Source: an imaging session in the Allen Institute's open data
# Somatostatin cells that need both a picture and an active mouse

When this mouse stopped running and settled, the somatostatin (Sst) interneurons of its visual cortex nearly stopped responding. The same pictures kept flashing and the eye stayed open, yet the responses fell to a fifth of their size. They began to return as the mouse stirred, before it ran again. Running was not enough on its own, because in front of a blank screen most of the cells were almost silent.

Of the 76 cells recorded, 71 made up this picture-driven majority. The other five, all in a higher visual area, lived by different rules. They were busy when the screen was blank, and four of them became active together when the mouse came to a halt.

## The cells and the experiment

Some background, from other work. Sst cells inhibit the dendrites of pyramidal neurons, the main excitatory cells of cortex. They draw excitation from many surrounding pyramidal cells, through synapses that strengthen during sustained firing. They also inhibit, and are inhibited by, a second class of interneuron, the VIP cells. Their activity therefore helps set how strongly a patch of cortex restrains its own inputs.

Here, two-photon imaging followed calcium in the Sst cells of a four-month-old male mouse for 75 minutes. Thirty-four cells lay in primary visual cortex (V1), at depths of 144, 225 and 320 µm. Forty-two lay in the neighbouring lateromedial area (LM), at 150, 225 and 284 µm. Not every labelled cell was measured, and the sample probably favours active ones. Calcium signals are given as a percentage of each cell's baseline fluorescence; they track firing but do not count spikes.

For an hour, one of eight natural images flashed for a quarter of a second, every three quarters of a second. The mouse could earn water by licking when the image changed, and an occasional flash was omitted. Five minutes of grey screen came before and after, and the session ended with ten showings of a 30-second film.

The images were very familiar, from 26 earlier sessions. On this day the mouse was a keen runner and a poor worker. It moved for 87% of the task hour but responded in time to only 33 of 279 changes, all but one of them in the first 33 minutes. The cells kept responding regardless. The majority reached half their peak about 0.11 seconds after each flash began, and peaked at about 0.26 seconds. Unless stated otherwise, the numbers below describe these 71 cells.

## Rest removes four fifths of the visual response

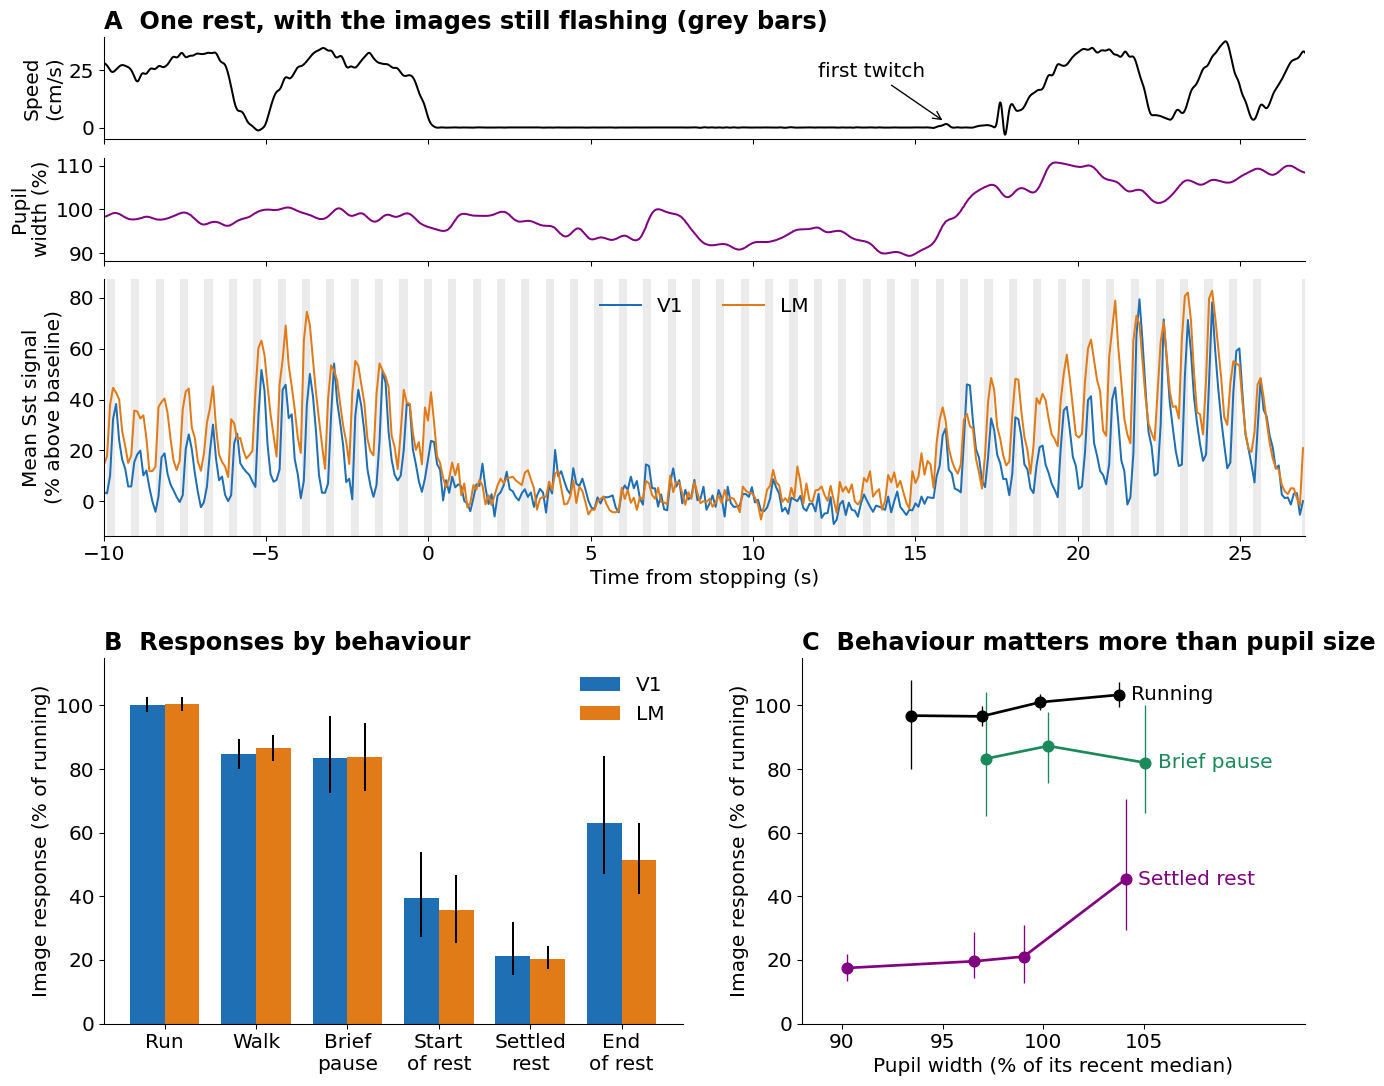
Panel A shows the deepest of the long rests. The flash-by-flash rhythm collapses in both areas within about a second of the stop. It reappears as the wheel twitches and the pupil widens, roughly two seconds before the mouse runs.

The other rests agree (panel B). In settled rest, meaning more than two seconds from any locomotion, responses were 21% of those to the same images during running (95% interval 17–26%). The two areas were alike, and 63 of the 71 cells lost more than half their response. Such rest was rare and mostly late, covering 95 flashes in 16 episodes, but each of the eight longest episodes gave a value between 13% and 26%. Equivalent stretches taken at random times never fell below 60%.

Speed itself mattered little. A slow walk of 2–10 cm/s already supported 86% of the running response, and there was no further gain above 20 cm/s. Nor did stopping guarantee silence. Responses stayed at 84% in pauses shorter than four seconds, but fell to 38% in the first two seconds of a longer rest. They recovered to about 60% in its last two seconds, when the mouse was often already fidgeting; before the first twitch of the wheel they reached only 36%.

In the stationary mouse, responses ranged from 19% when the pupil was narrow for that part of the session to 66% when it was wide. But narrow pupils came mostly in settled rest, and wide ones in brief pauses. At the same pupil size, responses were still far smaller in rest than in pauses or running (panel C). The cells seem to follow an active state that outlasts a brief pause, and which the pupil reflects only loosely.

Individual cells differed in degree more than in direction. Over all stationary flashes, 56 cells responded significantly less and at most one responded more. The middle half kept between 36% and 62% of their running response, and the most affected cells tended to be the same early and late in the session.

The eye does not explain the loss. It kept 98% of its visible area during rest, and responses were still only 20% when gaze matched its running position. The cells' baseline brightness barely moved, which argues against a shift of focus. The remaining responses also still carried visual information: they identified the image on 52% of resting flashes, against over 99% in running and 12.5% by chance.

Locomotion is known to enhance the responses of Sst cells to large stimuli (Pakan et al., 2016; Dipoppa et al., 2018). That contradicts the simplest account, in which running recruits VIP cells and so shuts Sst cells down. This session shows how steep the dependence can be, and that it does not require running itself. A likely mechanism is that arousal strengthens pyramidal responses and may also depolarise Sst cells directly, through acetylcholine or noradrenaline. A cell that sums many inputs against a threshold would turn a moderate change in each into a large change in output. Neither those inputs nor the modulators were measured here.

## Cells keep their own favourite images, within a local bias

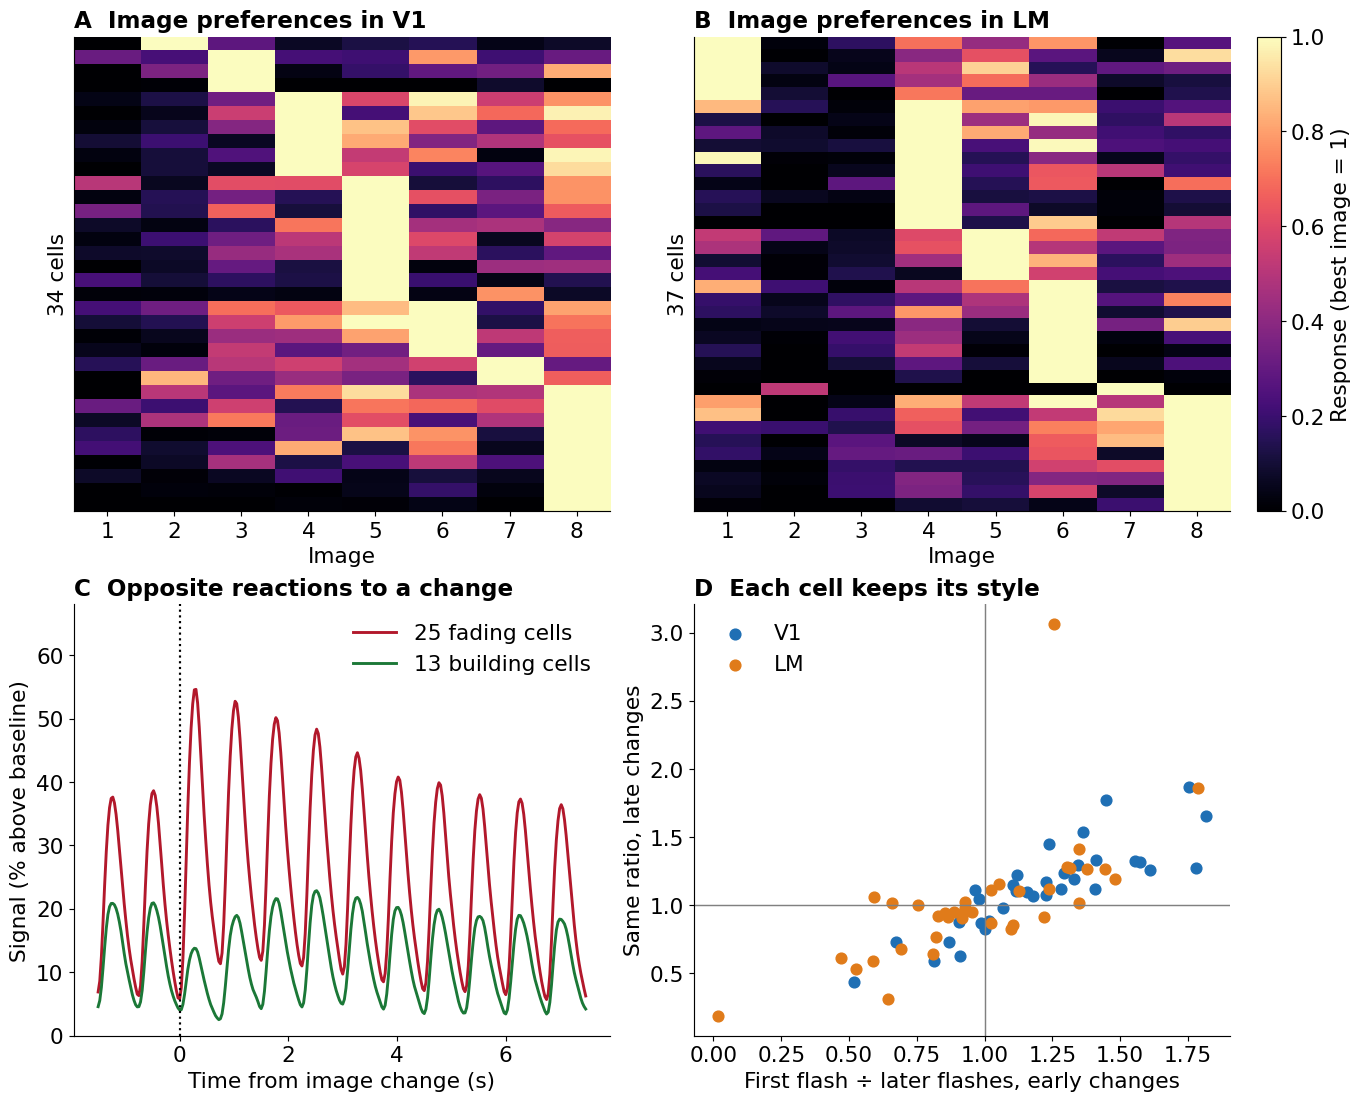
These cells were not indiscriminate (panels A and B). All 71 distinguished among the images. The typical cell gave more than half its best response to just two of the eight, and 14 cells did so to only one. Favourites varied: two cells shared a best image in 18% of pairs within an area and 17% between areas.

Each patch nevertheless had a bias. Image 3 drove 24 of the 34 V1 cells to at least a quarter of their best response, but only 5 of the 37 LM cells. Image 1 leaned the other way, recruiting 4 cells in V1 and 13 in LM. The summed Sst response differed about elevenfold between the best and worst images in V1, and about sevenfold in LM, although the images were matched in brightness.

This bias ran through the depths sampled. Average image preferences correlated at 0.75–0.98 between depths in one area, and at 0.27–0.67 between areas. Single cells were much less alike, at a median of 0.35 within an area and 0.19 between areas. Subtracting more of the glow from surrounding tissue lowered some of these correlations but barely changed which cells each image recruited.

The probable cause is partly shared input. Sst cells in one patch sample the same pyramidal population, which views one part of the screen, and some pictures will have much more structure there than others. The V1 and LM patches may simply have been looking at different places, so the contrast need not reflect different jobs for the two areas.

Preferences held through the hour, even as the mouse gave up the task. A cell's responses to the eight images in the first and last 20 minutes correlated at a median of 0.94, against 0.24 for mismatched cells. Forty-eight cells kept the same best image, and 14 more switched to their former runner-up. The early response patterns identified the image on 97% of late flashes.

Response size was less constant. It was 1.5 to 1.8 times its later level during the first 30 seconds of flashing, and mostly settled within two minutes. It then crept up by a median of 19% across the hour. That rise went together with changes in each cell's baseline brightness (correlation 0.60), and the pupil meanwhile widened by a quarter, so optical drift or the animal's state could explain it without plasticity.

## After a change of image, some cells fade and others build

The cells disagreed about what to do when a new image replaced the old one (panel C above). Twenty-five responded significantly more to its first flash than to its sixth through tenth, by a median of 35%, and then faded over about four seconds. Thirteen did the opposite. Their first response was 32% smaller, and they built up over the next two flashes.

These were the ends of a continuum, but a cell's place on it lasted the hour (panel D). The ratio of first to later responses correlated at 0.86 between early and late changes. It also carried over from a cell's best image to its second best (0.71). Licking and braking did not create the split: on 67 changes with steady running and no licks, fading cells began 51% high and building cells 25% low.

The outgoing image mattered about as much as the cell. When an effective image replaced another effective one, fading cells began about 45% high and building cells only about 10% low. When it replaced an ineffective one, fading cells began near their later level and building cells about 60% low. Building cells thus mainly needed to warm up after being idle.

The mixture differed between the two patches. V1 held 17 fading and 5 building cells, and its summed response was 17% above the later level on the very first flash. LM held eight of each and showed no clear increase on that flash (2%). By the third flash both were raised, by 24% and 21%. However, the typical cell at the middle V1 depth resembled those in LM, so this is not a clean rule about areas.

Heintz et al. (2022) found a similar division during sustained stimulation, with 68% of V1 Sst cells depressing and 32% sensitising. Fading probably reflects the adaptation of pyramidal inputs. The warm-up may reflect slowly strengthening excitation, although the indicator could contribute, since it responds more steeply when calcium is already raised.

## A film recruits the population in waves

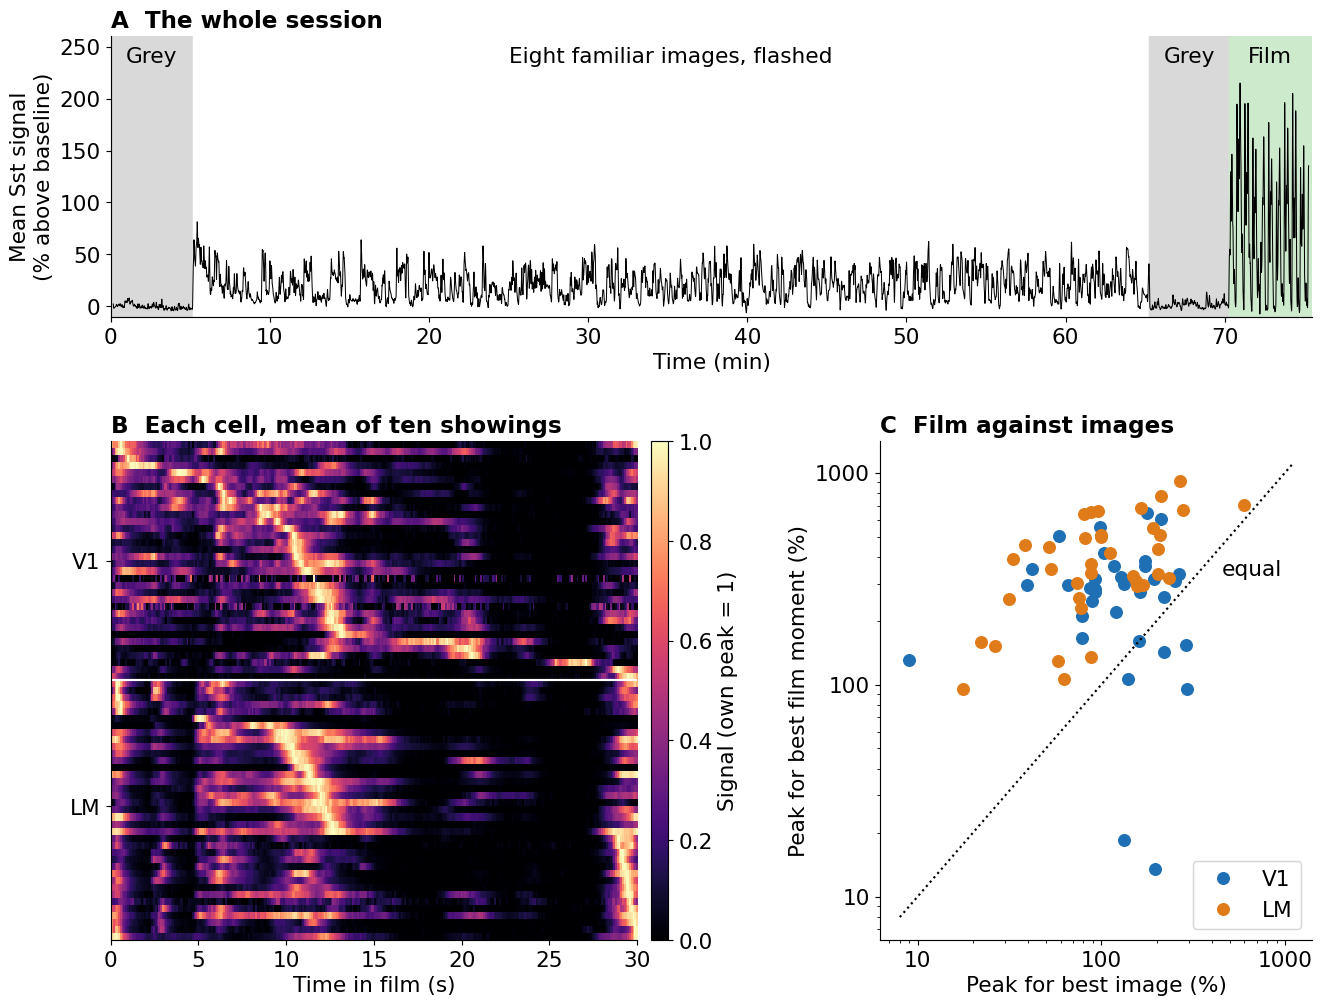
The task used only part of these cells' range (panel A). The median cell averaged 18% above baseline during the flashed images and 61% during the film. Its best film moment raised its signal by 317%, against 103% for its best image shown during running late in the task. The film won in 65 of the 71 cells (panel C), with the pupil a similar size in both periods.

Part of that advantage arises because calcium accumulates during a continuous stimulus. Allowing for this, the film's peak drive was only about 1.3 times that of the best image in V1, but still 2.5 times in LM. Responses to pictures were also a poor guide to responses to the film, with a correlation across cells of just 0.23. Two V1 cells that responded strongly to a single image almost ignored the film.

The film's effect was reliable and collective (panel B). Single showings correlated at a median of 0.79 within a cell, and the average V1 and LM time courses correlated at 0.84. Between 10 and 12 seconds, 64% of cells were above a quarter of their peak at any moment. Between 22 and 27 seconds, only 1% were. That lull came on all ten showings, whether the mouse was nearly still or running at over 30 cm/s.

A film can therefore be playing to an active mouse and leave this source of inhibition almost unused for seconds. Sst cells are known to favour large, high-contrast stimuli (Dipoppa et al., 2018; Millman et al., 2020). A reasonable guess is that the waves mark sustained, widespread contrast or motion, which would suit their strengthening synapses. The film frames were not available to test this, and a film also offers many more scenes than eight pictures do.

## Without a picture, the majority has little to say

On the grey screen the mouse ran most of the time, yet the median cell stayed within about 1% of its baseline. Fluctuations were close to measurement noise in 63 of the 71 cells before the task, and in 53 afterwards. When a flash was omitted, none of the 71 signals rose. They simply went on decaying until the next image.

What little spontaneous activity there was did not resemble the evoked patterns. During the task, cells in the same area with similar image preferences also fluctuated together from flash to flash; the two kinds of similarity correlated at 0.42. On grey that relationship vanished, at −0.04 before the task and 0.03 after. Sparse spikes could have escaped detection, so this does not exclude faint structure.

Running did not lift the majority on grey, and many LM cells brightened very slightly at stops instead. This differs from Dipoppa et al. (2018), who found that running generally raised Sst activity in front of a grey screen. In this mouse, the active state appears to amplify visual input while supplying too little drive to recruit the cells alone.

## Five LM cells work when the others are quiet

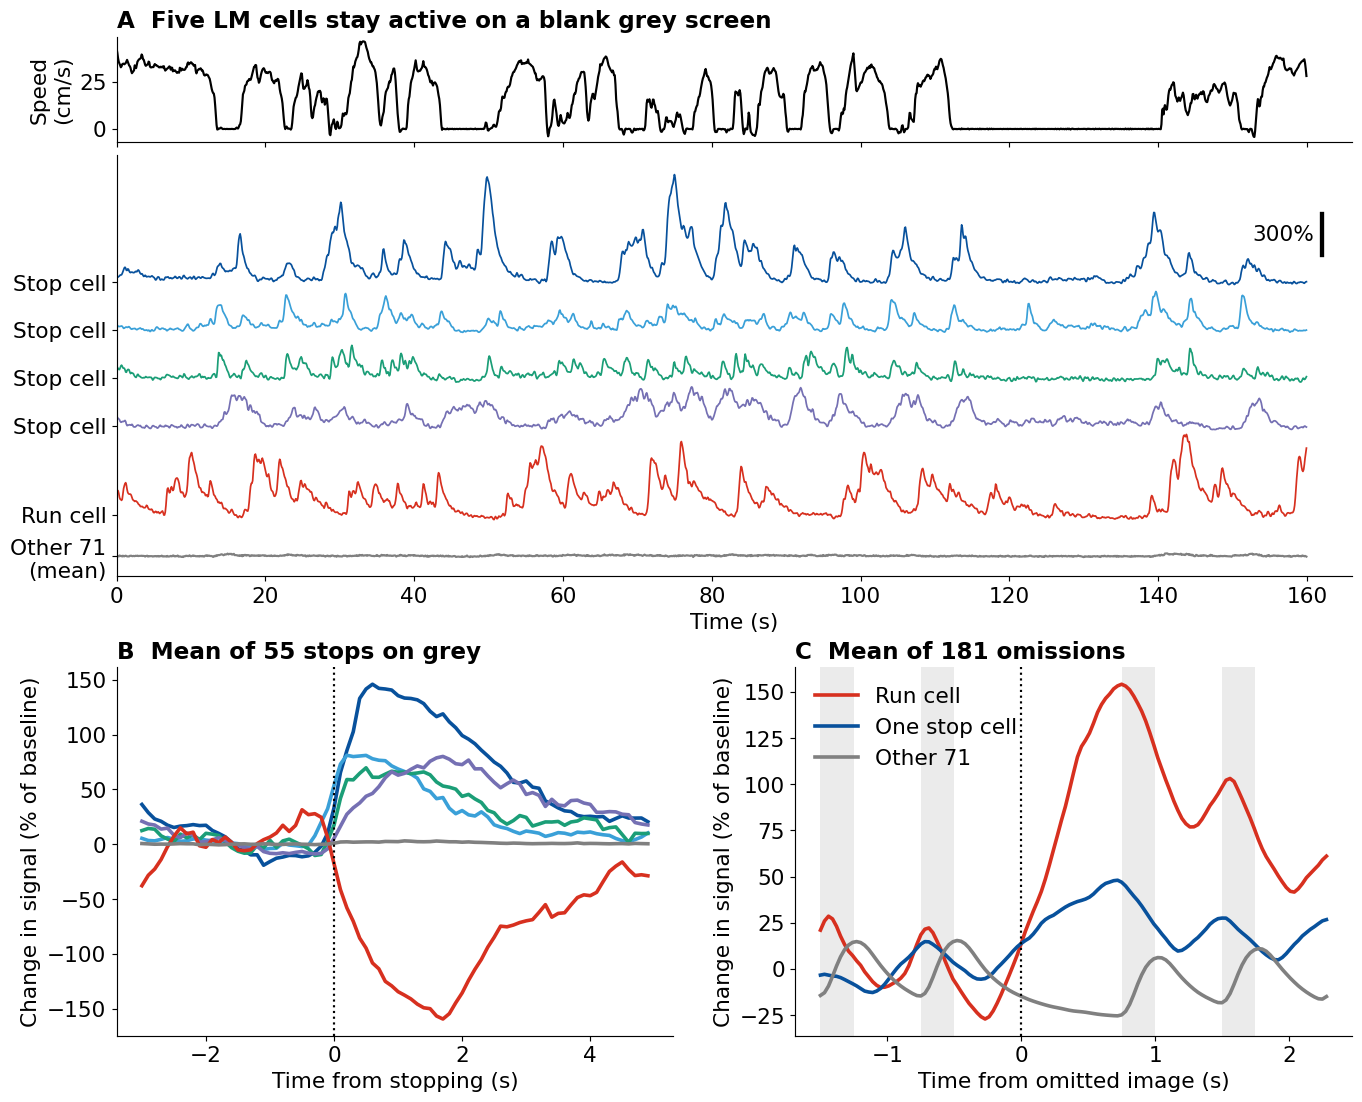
Five cells averaged about 30% or more above baseline in both grey periods, and a sixth, counted with the majority, was intermediate. All five were in LM, and four were among the 17 cells at its deepest level, 284 µm. The average image flash suppressed four of the five and barely affected the other, although one particular image could excite two of them.

The four deep cells rose and fell together, with pairwise correlations of 0.36–0.67, and burst when the mouse halted (panels A and B). Across 55 stops on grey, their signals rose by 57–133% of baseline, peaking within two seconds. They did the same during the task, and at stops without licking. Stopping was not their only trigger, however. They were also active during slow walking, and rose again as the mouse set off after 12 of 15 long rests. They were quietest in fast running and settled rest.

Movement of the brain is an unlikely explanation. The tissue around these cells brightened by only 4–14% at stops, and the other cells at that depth by a median of under 3%. The eye shifted at 93% of stops, but gaze shifts during steady running did not excite the four. They may signal a state between running and rest, or the movements that go with it.

The fifth cell, at 225 µm, did the reverse. It was active during running and dropped sharply at halts on average. It also climbed between flashes and kept climbing when one was omitted, gaining 141% (panel C). Only this cell and one stop cell, which gained 36%, rose significantly during omissions. This pattern is known from VIP cells viewing familiar images (Garrett et al., 2020), and it is a surprise in a cell labelled as Sst. It need not be a prediction signal, because release from suppression by the image would produce the same ramp.

The film set the five apart once more. Two were almost silent for its whole five minutes. The other three peaked between about 25 and 28 seconds, in or at the end of the majority's lull.

One guess is that the majority inhibits these cells, directly or by quieting their excitatory inputs, leaving them free to follow behaviour when the picture is weak. Their identity is unknown. Molecular subtypes of interneuron differ in how they follow brain state (Bugeon et al., 2022). This mouse line also labels some fast-spiking cells, 6–10% in most layers and 3% in upper V1 (Hu et al., 2013), so not all five need be true Sst cells.

## What the circuit appears to do

In this one mouse, most Sst cells became strongly active only when two conditions held together: their patch of cortex received an effective image, and the animal was in an active state. Which images worked was stable and partly shared among neighbours, while the reaction to a change depended on both the cell and the preceding image. If their calcium reflects their output, inhibition of pyramidal dendrites is strongest when visual excitation is likely to be strongest, and is largely withdrawn during rest and blank views. A few LM cells are active in those visual gaps. The effect of either group on pyramidal neurons was not recorded.

